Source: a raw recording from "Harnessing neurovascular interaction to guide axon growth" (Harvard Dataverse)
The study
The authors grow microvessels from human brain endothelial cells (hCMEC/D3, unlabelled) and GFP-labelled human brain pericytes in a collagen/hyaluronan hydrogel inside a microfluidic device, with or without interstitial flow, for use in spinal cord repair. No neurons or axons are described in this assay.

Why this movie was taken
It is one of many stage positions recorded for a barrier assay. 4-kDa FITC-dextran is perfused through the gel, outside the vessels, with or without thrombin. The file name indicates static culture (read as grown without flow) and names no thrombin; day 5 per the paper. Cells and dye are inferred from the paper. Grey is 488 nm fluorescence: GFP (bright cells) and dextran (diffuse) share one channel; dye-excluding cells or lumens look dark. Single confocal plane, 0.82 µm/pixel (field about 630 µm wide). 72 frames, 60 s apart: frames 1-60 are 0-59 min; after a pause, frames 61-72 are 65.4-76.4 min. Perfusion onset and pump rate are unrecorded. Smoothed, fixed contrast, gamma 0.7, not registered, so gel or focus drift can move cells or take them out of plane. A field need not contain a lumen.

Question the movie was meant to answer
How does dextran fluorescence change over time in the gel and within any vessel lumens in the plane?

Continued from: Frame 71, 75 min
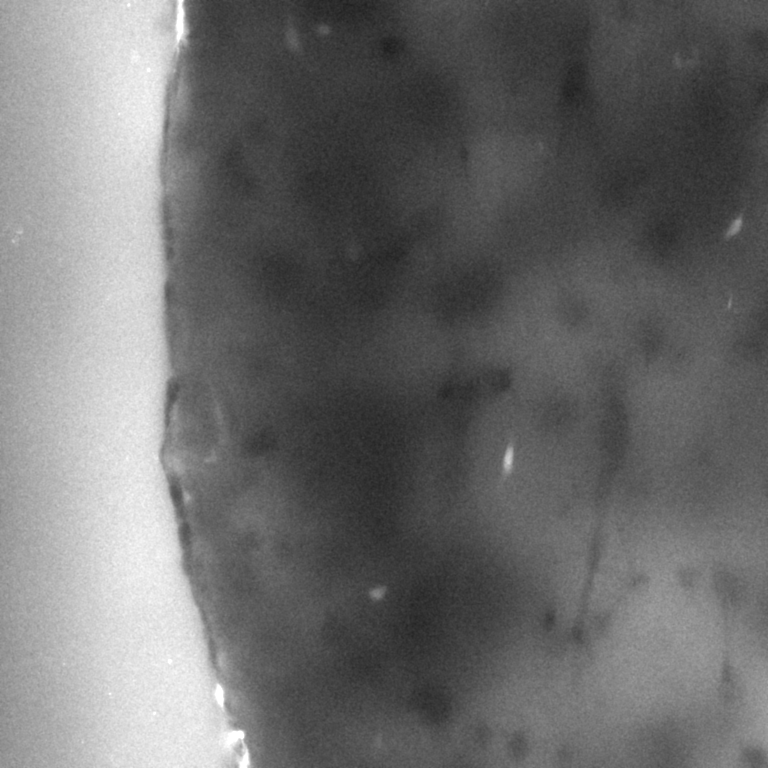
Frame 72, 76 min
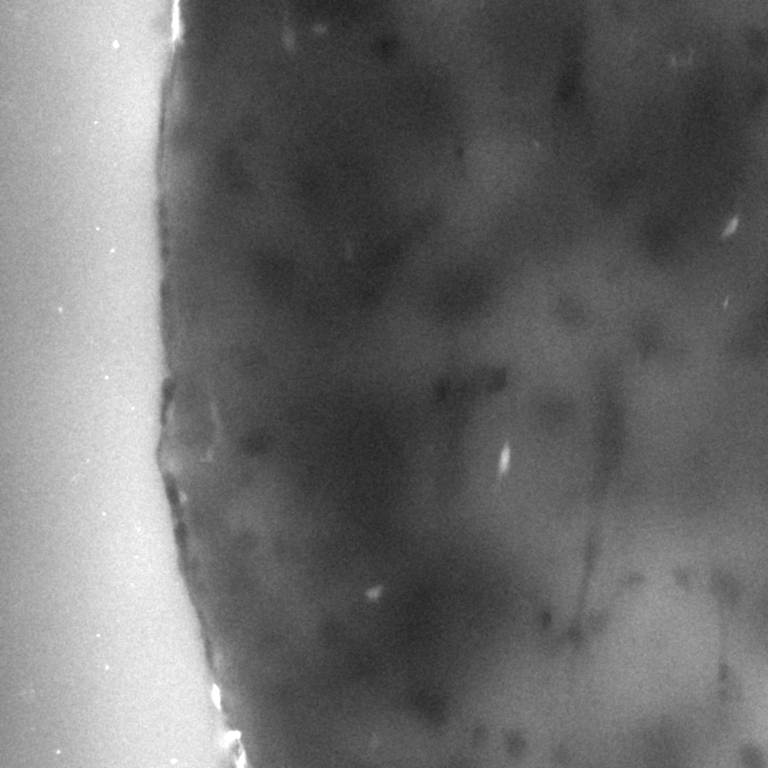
Dextran ends the recording at its plateau: the gel beside the lining and the deep gel keep their brightness to within 1–2% over this minute, and the step at the face stays steep. More sharp particles appear in the channel, so particles are still being exchanged there, but their number does not measure the dye supply. The long quiet phase behind the lining, with later filling in the depth, leaves the cause of the step open: low partitioning or weak signal at the gel edge, very slow leakage, or entry balanced by loss.

The lining and pericytes at all depths shift together by about 3 µm toward the channel within this single minute, which is drift of the sample rather than migration. At the bulge, the pocket's border remains faint, as a pericyte process lying partly out of focus would, and no dye spreads from the pocket. The mid-gel dark body keeps its two joined lobes.

The dark strands are probably endothelial cells, but without a resolved lumen this field leaves vessel barrier function unmeasured.

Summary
Endothelial cells and GFP pericytes share a hydrogel, and 4-kDa FITC-dextran reaches it from an adjacent fluid channel. Flattened cells, probably endothelial with some pericytes, line the gel face. At the start the gel holds little dye. It then fills unevenly: the zone behind the lining reaches half its rise in about 8–9 min and levels off by about 30 min at roughly 30% of the channel, while deeper gel takes 11–17 min and creeps upward until about 65 min. No sharp front is seen, and the step at the face persists throughout.

Dye crossing an open face should fill the nearest gel within a minute or two, so minutes-long entry suggests a resistive lining or supply from outside this plane. The inward lag fits dye spreading over hundreds of micrometres. However, the lower-right gel ends brighter than the gel behind the lining, so it was probably not fed through that zone alone, or the gel edge looks too dim for its dye content.

Pericytes keep their arrangement and move with the gel. Over the whole movie the face shifts about 40–53 µm toward the channel, the mid-gel pericytes about 38 µm and the farthest about 28 µm, which points to gel deformation on top of drift. A GFP-bright process at the bulge slowly fades, probably by leaving focus. Dye-poor strands become clearer as the matrix brightens, but resolve no lumen.

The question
The movie answers this partly. For the gel, dextran fluorescence rises steeply over the first 20 min, is then flat behind the lining, and rises another 10–30% in the deep gel before flattening after about 65 min. It always stays well below the channel. The cause of that gap is not settled. Low partitioning is not a strong favourite: dilute collagen admits far larger solutes almost fully [PMC13492384], and in another static field recorded the same day the deep gel came within about 10% of its brightest dye-filled edge, although a dim strip beside that edge persisted.

For vessel lumens there is no answer. The dark strands and patches could be endothelial cell bodies, cords or out-of-focus lumens, and none shows a wall around a dye-free interior. Vessel permeability cannot be measured here, and this field alone cannot reveal any effect of thrombin.

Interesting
1. Cells line the gel face, and the dye step stays there. They may form an unintended barrier that limits dye delivery to the vessels. I am fairly sure of the lining but unsure that it resists dye: hCMEC/D3 layers are usually leaky, with resistances of only about 5–12 Ω cm² [PMC4176484]. A dim, light-losing gel edge is the main rival. VE-cadherin and ZO-1 staining, z-stacks and cell-free gels would separate these; photobleaching recovery in the gel would measure diffusion.

2. In the upper field the gel face advances about 22 µm further than the farthest pericyte, equivalent to roughly 5% stretch, while the lower field shows almost none. Swelling or perfusion pressure could cause this, and cells would feel the strain. My confidence is moderate, since rotation or focus change could contribute. Beads in the gel and on the glass, with the pump on and off, would test it.

3. A thin dark strand runs to a small branched patch deep in the gel, faint from the start and clear by about 11 min. It could be an endothelial cord before lumen formation, or a narrow vessel. Confidence in either is low. CD31 staining with z-stacks, or a second dye perfused inside vessels, would tell.

